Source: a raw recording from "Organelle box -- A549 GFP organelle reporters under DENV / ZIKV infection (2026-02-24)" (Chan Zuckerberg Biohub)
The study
Live A549 human lung adenocarcinoma cells, each well carrying one GFP-tagged organelle marker, were imaged in 3D every 6 h on a spinning-disk confocal under dengue virus, Zika virus or no infection (two uninfected wells).

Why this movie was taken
It is one of 9 dengue fields with the RAB11A marker, filmed alongside Zika (9 fields) and uninfected (17 fields) ones so that organelles can be compared between conditions. Nobody chose it for what it shows. Left panel: GFP-tagged RAB11A, marking recycling endosomes, as a maximum projection that may not span the cells' whole depth; gamma 0.7, fixed contrast, brightest parts can saturate. Right panel: label-free phase of the same field, one plane, reconstructed from brightfield. Scale 0.352 µm per pixel. Only 4 frames, at 0, 6, 12 and 18 h after the first; filming began a few hours after virus was added, dose not given. No channel reports which cells are infected. Cells can move, divide or detach unseen between frames. Bleaching, drift and focus are uncorrected; fields of one well may overlap and are not independent replicates.

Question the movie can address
Do the RAB11A signal, cell shape or cell number change over 18 h in a dengue-exposed well, and how does this compare with the Zika and uninfected wells?

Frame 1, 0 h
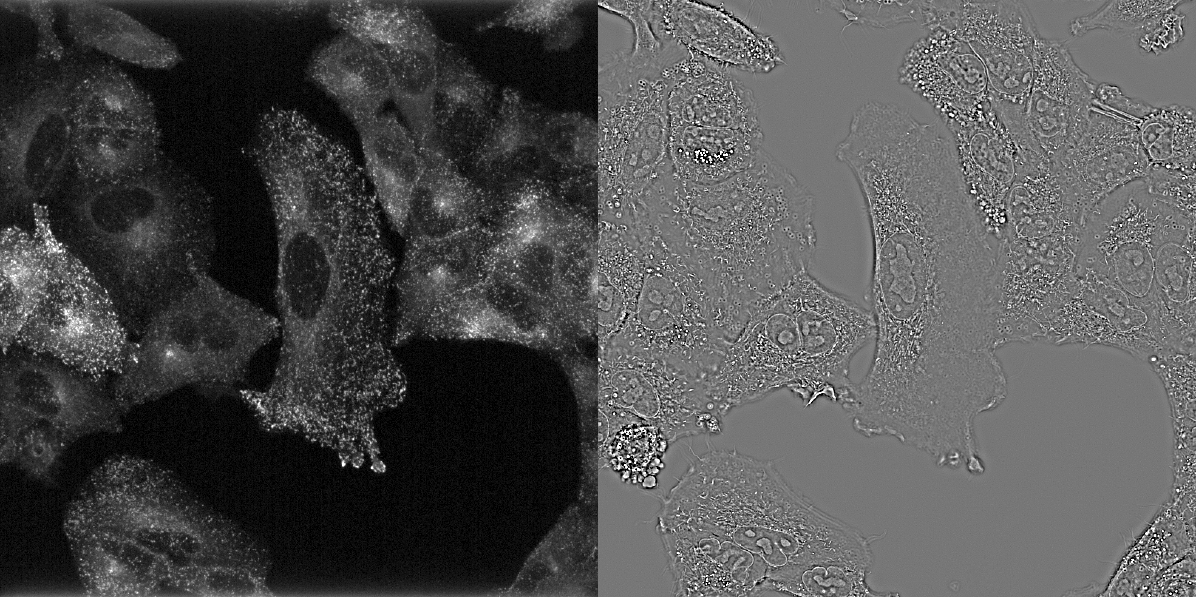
RAB11A is a small GTPase that, in its GTP-bound form, recruits motors and tethers to recycling endosomes. These carriers return internalised receptors and membrane from a hub near the centrosome to the cell surface. Dengue enters by endocytosis and replicates on ER membranes, and other work has implicated RAB11 in flavivirus release, so infection could plausibly alter this compartment. No channel shows which cells are infected.

At this first time point, a few hours after virus addition, most A549 cells are spread and attached in islands around open substrate, with intact nuclei and clear nucleoli in phase. RAB11A is excluded from nuclei and sits on small puncta over a diffuse haze, probably cytosolic protein. Several cells gather it beside the nucleus, including a compact spot in the cell with two nuclei, consistent with the pericentrosomal hub. The large elongated cell instead spreads its puncta outward and crowds them at its lower margin and protrusions, as if carriers were supplying membrane to a motile edge. Signal differs greatly between neighbours, most likely through differing tag expression, so brightness alone cannot indicate infection. One rounded, coarsely granular cell at the island's edge looks stressed or dying, but a single such cell cannot be attributed to dengue.

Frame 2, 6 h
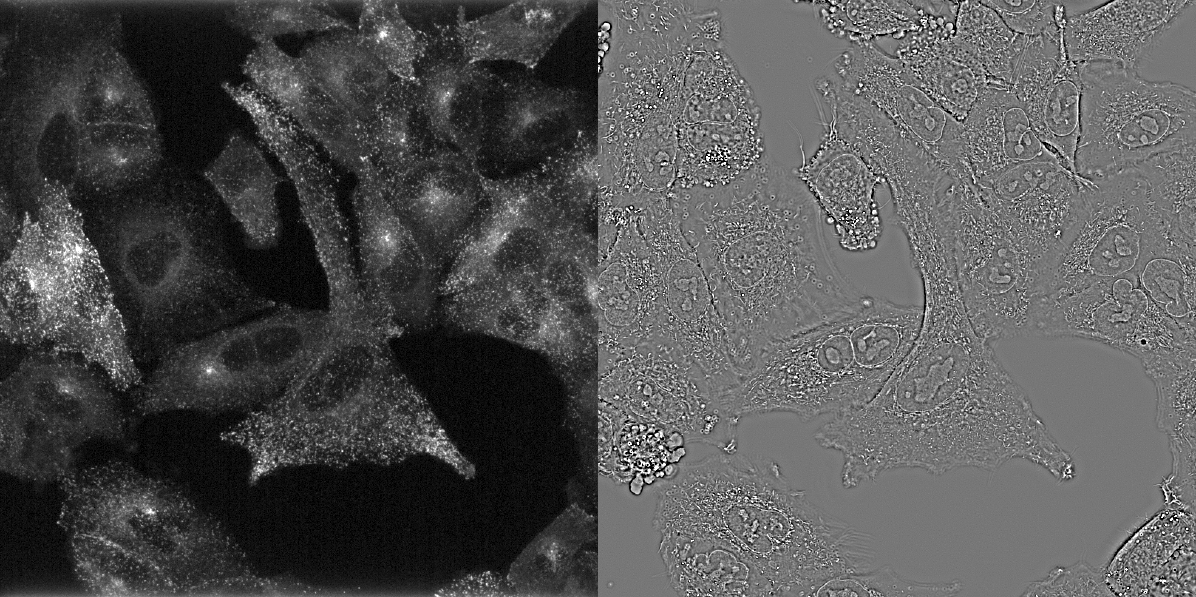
The large elongated cell has pushed its nucleus and cytoplasm toward the RAB11A-rich margin it had at 0 h, supporting the idea that this margin was its leading edge. The nucleus advanced about 37 µm, more than its own length, yet the front corners lie only a few micrometres beyond the earlier protrusions and the rear tip has not advanced. So this is mainly translocation within a cell still anchored at both ends, which draws the rear into a long, thin tail behind a broad two-cornered front. RAB11A puncta crowd the corners but also the tail tip, so delivery to the front cannot be the whole story. In A549 cells the RAB11 partner RCP promotes motility through recycling of adhesion receptors (PMC5739595); simple packing in the narrow tail could also contribute.

The hub is not uniformly lost: the binucleate cell keeps its compact spot, and two neighbours show tighter juxtanuclear foci and a sharper RAB11A line along their shared border, perhaps reflecting junctional recycling. One cell has exchanged its juxtanuclear patch for a faint perinuclear ring. Its nucleus, still enclosed, has lost its large nucleoli for a finely mottled texture, which suggests it is entering mitosis rather than responding to virus. A granular, blebbed cell without a clear hub now occupies the gap, and the earlier stressed cell still looks fragmented.

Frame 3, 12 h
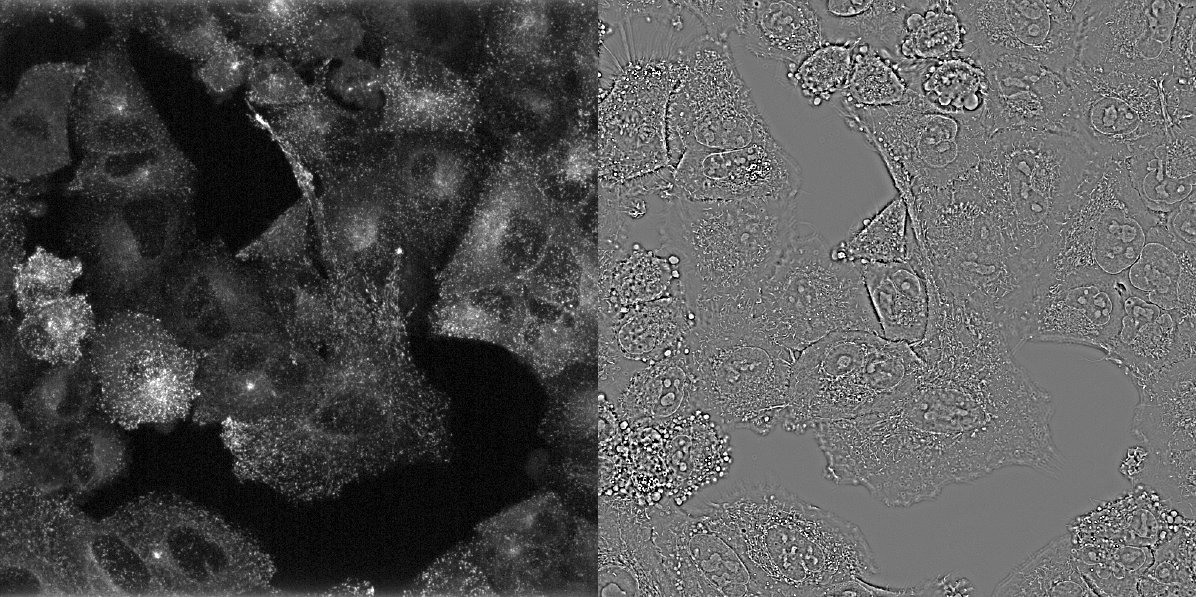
Cells are dividing as the field fills: cell cover has risen from about 77% to 83% since 6 h. In the upper island one rounded, blebbed cell holds two short, bright RAB11A bars about 7 µm apart and shows no nuclear outline in phase. This is the pattern expected if its hub had split between two spindle poles; RAB11A and recycling endosomes are known to contribute to spindle organisation (PMC6855566). Its rounded neighbours include a touching pair with one focus each, probably new daughters, so rounding here need not mean death.

Where the ring-bearing cell sat, two dim cells carry diffuse patches beside their nuclei, as expected if it divided and its hub re-formed. The intensely labelled group on the left, two abutting cells at 6 h, is now three compact cells: a touching pair, possibly daughters, and a spread cell with a strong juxtanuclear cluster.

The large migrating cell has slowed: its nucleus moved only about 13 µm, and its concave front has become a broad, convex lamella. Its tail is still attached far behind. RAB11A puncta have left one corner and dispersed, but crowd the thinning tail, favouring packing there as the tail narrows. The blebbed cell in the gap has probably re-spread beneath that tail. The binucleate cell's hub persists, so there is no uniform dengue-like change.

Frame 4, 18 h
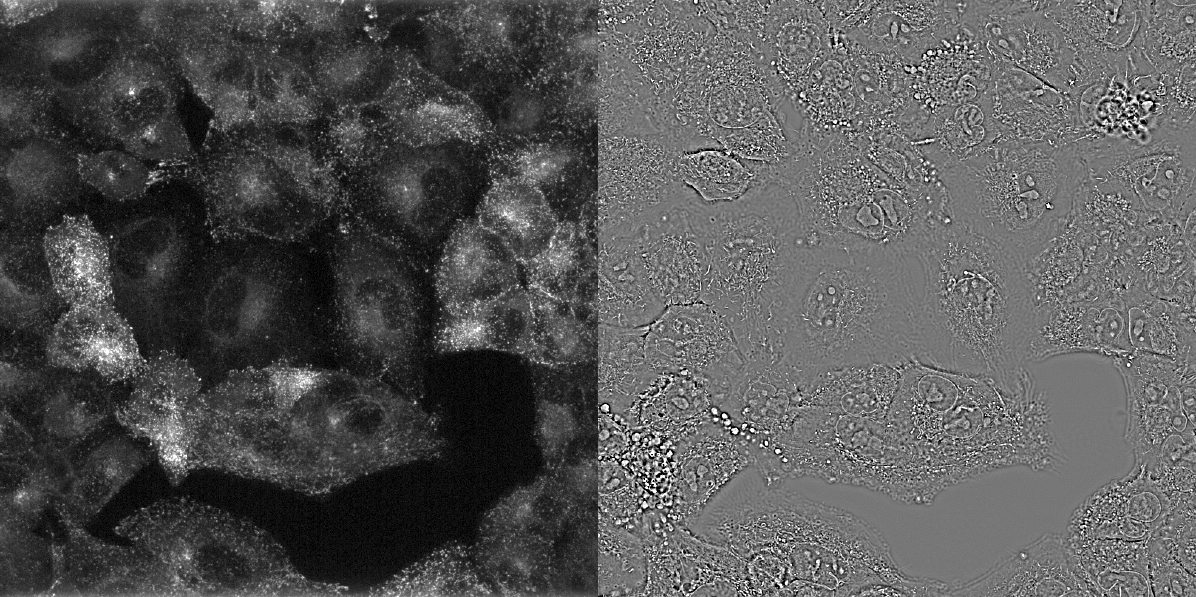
The large migrating cell has probably released its rear. Its long tail is gone while its front has not advanced, and its probable nucleus has shifted about 30 µm sideways and back from the former right-hand side, so the forward stride has stopped. The binucleate cell has probably moved with or over this body: two adjacent nuclei matching its pair now lie in the right half, with granules and a RAB11A focus beside them. That focus is fuzzier and dimmer than before, but the hub persists. The dense RAB11A patch at the upper margin coincides with a granular zone beside a separate nucleus, so it more likely belongs to a closely apposed, strongly labelled neighbour, as its own juxtanuclear cluster, than to endosomes drawn back from the tail.

The upper gap has nearly closed, with thin, dim cells spread into the space the tail left; cell cover has reached about 90%. On the right, cells pack tighter, with RAB11A lining their borders. The intensely labelled cells now form a chain of three, each elongated or reshaped but still rich in puncta.

Most of the blebbed upper cluster has flattened again, and two neighbours there share a straight border with a RAB11A cluster on each side, as re-spread daughters would. This argues against wholesale death. One fragmented body at upper right lies against an intact nuclear outline, so it may be a dead cell resting on a living one. Overall, crowding, division and migration dominate, and nothing can be tied to dengue.

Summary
RAB11A directs recycling endosomes that return internalised membrane and receptors to the cell surface, often from a hub beside the nucleus. Here its distribution follows each cell's shape and division state more than any well-wide trend. At 0 h several cells had juxtanuclear hubs, while the large elongated cell had peripheral puncta crowded at its lower margin. By 6 h that cell's nucleus had advanced about 37 µm toward this margin while its ends barely moved, leaving a thin, RAB11A-rich tail. By 12 h it had slowed and spread a convex front, with the tail still attached. By 18 h the tail was gone and the body was broad, probably after rear release, with the binucleate cell and a strongly labelled neighbour pressed against it. Neighbours meanwhile filled much of the upper gap. Division contributed: one cell replaced its hub with a ring as its nucleus became mottled at 6 h, and two dim cells stood there at 12 h; another, rounded at 12 h, held two pole-like RAB11A foci. Most rounded cells had flattened by 18 h, while one fragmented body appeared at upper right.

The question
This movie answers the question partly. RAB11A distribution and cell shape clearly change, but differently in each cell. Hubs persist, including in the binucleate cell, probably to 18 h. Cell cover rose from about 68% to 90%, through division, migration and spreading that 6 h intervals cannot fully separate. Mean RAB11A signal within covered area rose only about 7%, and the punctate share was unchanged. Death is limited to a few suspected cells. A small comparison gives no clear dengue effect: cover also rose in two uninfected fields (55 to 90% and 72 to 98%), two Zika fields (76 to 96% and 75 to 89%) and another dengue field (45 to 80%), and mean signal changed by no more than about 6% in each. The punctate share fell by about 11 to 13% in both uninfected fields but not clearly in the virus-exposed ones. With so few fields, different starting densities and one virus-exposed well per virus, that is only a hint. Rounded, blebbed cells also occur without virus. Infected cells are unmarked, so a per-cell effect cannot be excluded.

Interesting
1. RAB11A appears to disperse and split as cells divide: a hub gave way to a ring around a mottled nucleus at 6 h, and a rounded cell at 12 h had two foci about 7 µm apart. Recycling endosomes probably follow the centrosomes to the spindle poles. Confidence is moderate, because no chromosome or spindle marker is present. Imaging every few minutes with labelled histone and tubulin would test it.

2. The binucleate cell keeps one compact RAB11A focus from 0 to 12 h, and probably a fuzzier one at 18 h, suggesting that its centrosomes cluster into a single recycling hub. The focus is clear, but its centrosomal identity is a guess and the 18 h match rests on nuclear appearance. Co-imaging a centrosome marker and briefly depolymerising microtubules would test it.

3. RAB11A lines borders between tightly packed cells on the right at 18 h, possibly reflecting junctional recycling as contacts mature. Confidence is low, because overlapping edges in a projection could mimic a line. Z-sections with E-cadherin labelling and recycling assays at controlled densities would distinguish these.

